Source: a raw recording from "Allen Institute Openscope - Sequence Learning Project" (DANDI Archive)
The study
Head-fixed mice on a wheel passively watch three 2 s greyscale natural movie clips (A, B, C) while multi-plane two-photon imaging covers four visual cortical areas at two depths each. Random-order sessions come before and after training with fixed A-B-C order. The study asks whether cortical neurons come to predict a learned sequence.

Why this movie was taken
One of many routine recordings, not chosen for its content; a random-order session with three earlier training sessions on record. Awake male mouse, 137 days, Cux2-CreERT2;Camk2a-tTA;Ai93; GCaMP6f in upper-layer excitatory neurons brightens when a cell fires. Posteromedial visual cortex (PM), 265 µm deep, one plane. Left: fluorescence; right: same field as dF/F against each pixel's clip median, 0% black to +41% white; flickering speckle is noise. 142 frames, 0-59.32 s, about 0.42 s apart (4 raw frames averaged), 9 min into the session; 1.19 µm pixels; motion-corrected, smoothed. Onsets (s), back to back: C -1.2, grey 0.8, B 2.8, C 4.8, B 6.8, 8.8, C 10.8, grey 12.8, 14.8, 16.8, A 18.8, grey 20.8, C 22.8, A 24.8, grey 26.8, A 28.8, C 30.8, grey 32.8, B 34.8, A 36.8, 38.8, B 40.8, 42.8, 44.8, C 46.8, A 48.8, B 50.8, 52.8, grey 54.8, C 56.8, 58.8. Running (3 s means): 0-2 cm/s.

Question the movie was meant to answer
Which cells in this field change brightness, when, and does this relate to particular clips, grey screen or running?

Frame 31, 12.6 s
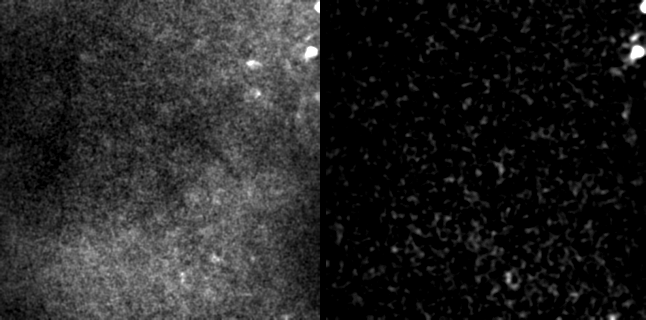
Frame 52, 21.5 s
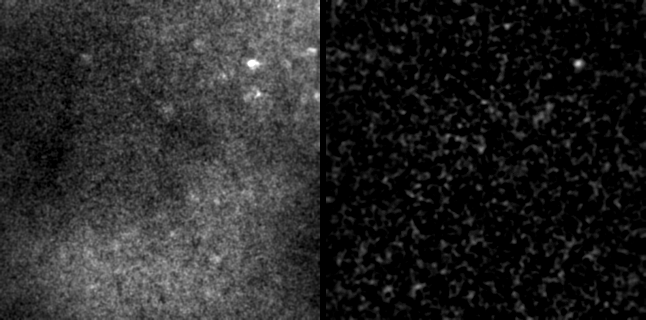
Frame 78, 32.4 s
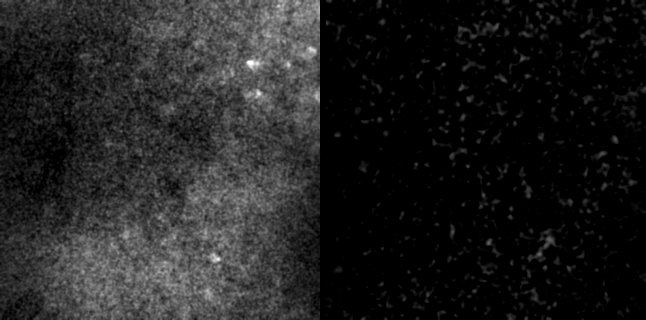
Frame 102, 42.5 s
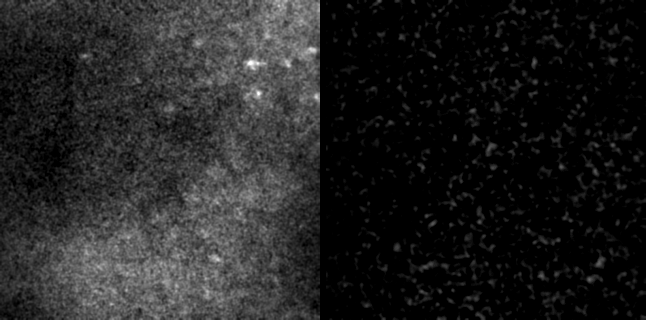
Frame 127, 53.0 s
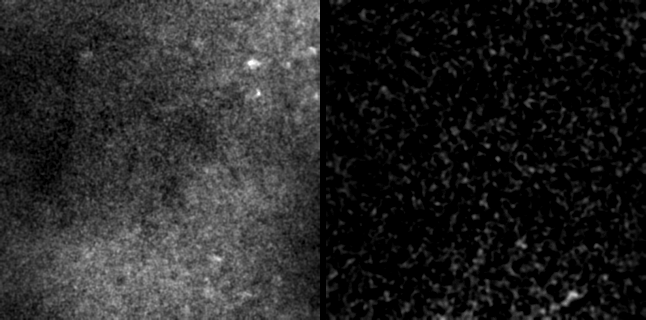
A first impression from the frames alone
Two adjacent sources together mark every B that repeats a B. Seen: the small source is raised at about 9.7-10.1, 43.3-43.8 and 53.5-53.9 s, roughly 1 s into a B that follows another B. The neighbour is raised from 44.6 to 46.7 s, spanning the fourth repeat, and again with the source near 53.9 s. The small source is silent in the five Bs that follow grey, C or A, including both trained A-to-B transitions. Inference: a response to an unexpected repeat in a mouse trained on A-B-C, at a fixed phase of B, or facilitation by a recent B. Only four repeats exist, the source was chosen afterwards, and the neighbour began about 0.2 s before or around its B onset, so its event may be unrelated. The two could be one neuron's soma and process.

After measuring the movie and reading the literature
A tiny spot lit when one clip repeated
In one minute of mouse visual-cortex imaging, one small bright spot lit up in three of four showings of clip B that followed another B and in none of five other B showings, but four repeats are too few to tell a repeat signal from an unreliable response to clip B.

The deciding tests could not be run: a session-long count of responses to B by its predecessor, the same before training, and eye position. What follows rests on one small source in one minute.

The first reader described two neighbouring sources in posteromedial cortex that together mark every clip B following a B. The small source's events are real. Unmixed from its neighbour, it has three events, with peak z of 6-8, all 0.5-1.3 s into a repeated B. In that window the five other Bs average 0.018 +/- 0.031 dF/F, though one A-to-B (0.11) exceeds every non-B trial; repeats give 0.44, 0.48, 0.45 and 0.05. Seen: 3 of 4 repeats, 0 of 5 others. Motion stayed within 0.3 px and no frames were duplicated. Four-frame averaging and smoothing could not create a localised event in three separate Bs, but they blur onsets to 0.4 s, and the one-minute excerpt could produce the 3/4 v 0/5 split by chance.

"Together" and "every" do not hold. The fourth repeat was credited to the neighbour, whose rise straddles that B's onset; its second event comes about 1 s later in its B. The pair's traces are nearly uncorrelated (r 0.08). The neighbour goes rather with a third source 41 um away (r 0.74, mostly from one event), amid wider bursts that also occur without it. I infer different cells or processes.

Is the small source repeat-gated? If it simply answers 3 of 9 Bs, all are repeats with p 0.048. Allowing for the six sources with three or more events, p is 0.11-0.13 when predecessors are shuffled within clips, and 0.013-0.074 when all trials are shuffled. Circular shifts favour the finding. Repeated Bs were busy in this clip, 20 events v 6, but the small source fired when few others did (0-3 of 63), so a shared burst does not explain it. Another B-locked source here was not repeat-selective (1/4 v 2/5), nor were seven in another mouse's PM, pooled (7/14 v 25/49), though one leaned that way. None of three other random-order movies has a repeat-only B source, a weak test as AM had no B-locked source at all.

The same field in training showed no such events in ten A-to-B transitions, but the spot is not visible there, and a marginal B-locked signal points the other way. It decides nothing.

The record contains no result on repeats, and no paper on the dataset was found. Nearest is PMC10849505: in V1, one of 107 B-responsive cells fired exclusively in the omitted element when B was held. Sparse, stochastic clip episodes are known in V1. An ordinary unreliable B response is the best reading (about 70%); repeat-gating remains possible, and surprise cannot be separated from recency.

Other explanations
1. Repeat-facilitated or unexpected-repeat B response of this one source (about 20%). For: 3/4 v 0/5 with a clear amplitude gap. Against: 1 of 4 repeats empty, post hoc choice, corrected p 0.11-0.13 within clip. Surprise after A-B-C training cannot be separated from plain recency of B.
2. State or eye-position change shared by the field (about 10% for the small source). For: in this clip 20 detected events fell in 4 repeated Bs v 6 in 5 others, exact p 0.04 by trial. Against: during the small source's own six frames only 0-3 of 63 other sources were active, median 2, the phase is consistent, and running is 0. The field-wide excess is not significant elsewhere (AM p 0.36, PM 0.50, LM 0.75). Eye position is untested.
3. Both sources are one neuron (under 10%). Different centres and shapes, r 0.08, each active while the other is silent. Two independently active processes of one cell are not excluded.
4. Motion, focus, noise or stray light: unlikely as the main cause.

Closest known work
Nearest, PMC10849505 (opened, passages): multi-day sequence learning in V1 L2/3 with ABCD, ABBD and ACBD gratings. Activity rises when C is omitted by holding B; no substitution error; of 107 B-responsive cells one fired exclusively in the omitted element. Same: a trained order, B continued instead of C, rare exclusive cells. Differs: V1, gratings, BB is one 500 ms stimulus, many trials. What would be left as new is a repeat-gated response to a natural clip in PM, which is not established here.
PMC8397750 (opened, passages): V1 cells answer natural clips with sparse, precise, stochastic episodes. Same: one phase, missed trials. Differs: no order manipulation, V1.
PMC12803279 (opened, passages): V1 L2/3 global/local oddball; adaptation dominates for an unexpected repeat and deviance detection is absent. Same: unexpected repeat. Differs: opposite sign, V1, gratings.
PMC7435179 (opened, passages): posterior parietal cortex oddball, adaptation to frequent stimuli. Opposite sign.
PMC9981605 and PMC10860604 (abstracts only): responses to expectation or pattern violation.

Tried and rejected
Motion, focus and saturation check (negative). Same-neuron reading (not supported). Field-wide B-repeat preference: nominal p 0.04 in this clip only. Repeat-only B sources elsewhere: none, but few repeats and 0 B-locked sources in AM.
Training PM movie of the same mouse (5 days younger), registered to this field (global NCC 0.767 at shift (-1,+20), local 0.686-0.711 at (-2,+19)): in 10 A-to-B transitions no event like those here (largest frame about 0.15, noise SD 0.06, v 0.5-0.7). This fits repeat-gating, but the spot's contrast in the mean image is 0.079 in the main movie (field SD 0.032) and 0.003 in training (field SD 0.014), so the source may be out of plane; not counted. A weak B-locked signal there (+0.032 dF/F, label-permutation p 0.024, 3% of random sites as large) would argue against gating; it is fragile for the same reason.
The automatic detector merged the small source with its neighbour; it was added by hand for checks, which favours the finding. A check failed on a script error and was rerun as a check.
Correction of my first version: it said that B sources in the mouse-703100 movie answered B after A, grey or B alike. That holds pooled (7/14 v 25/49), not for each source. It also said that the neighbour's first event begins before the repeat, which frame averaging does not resolve.

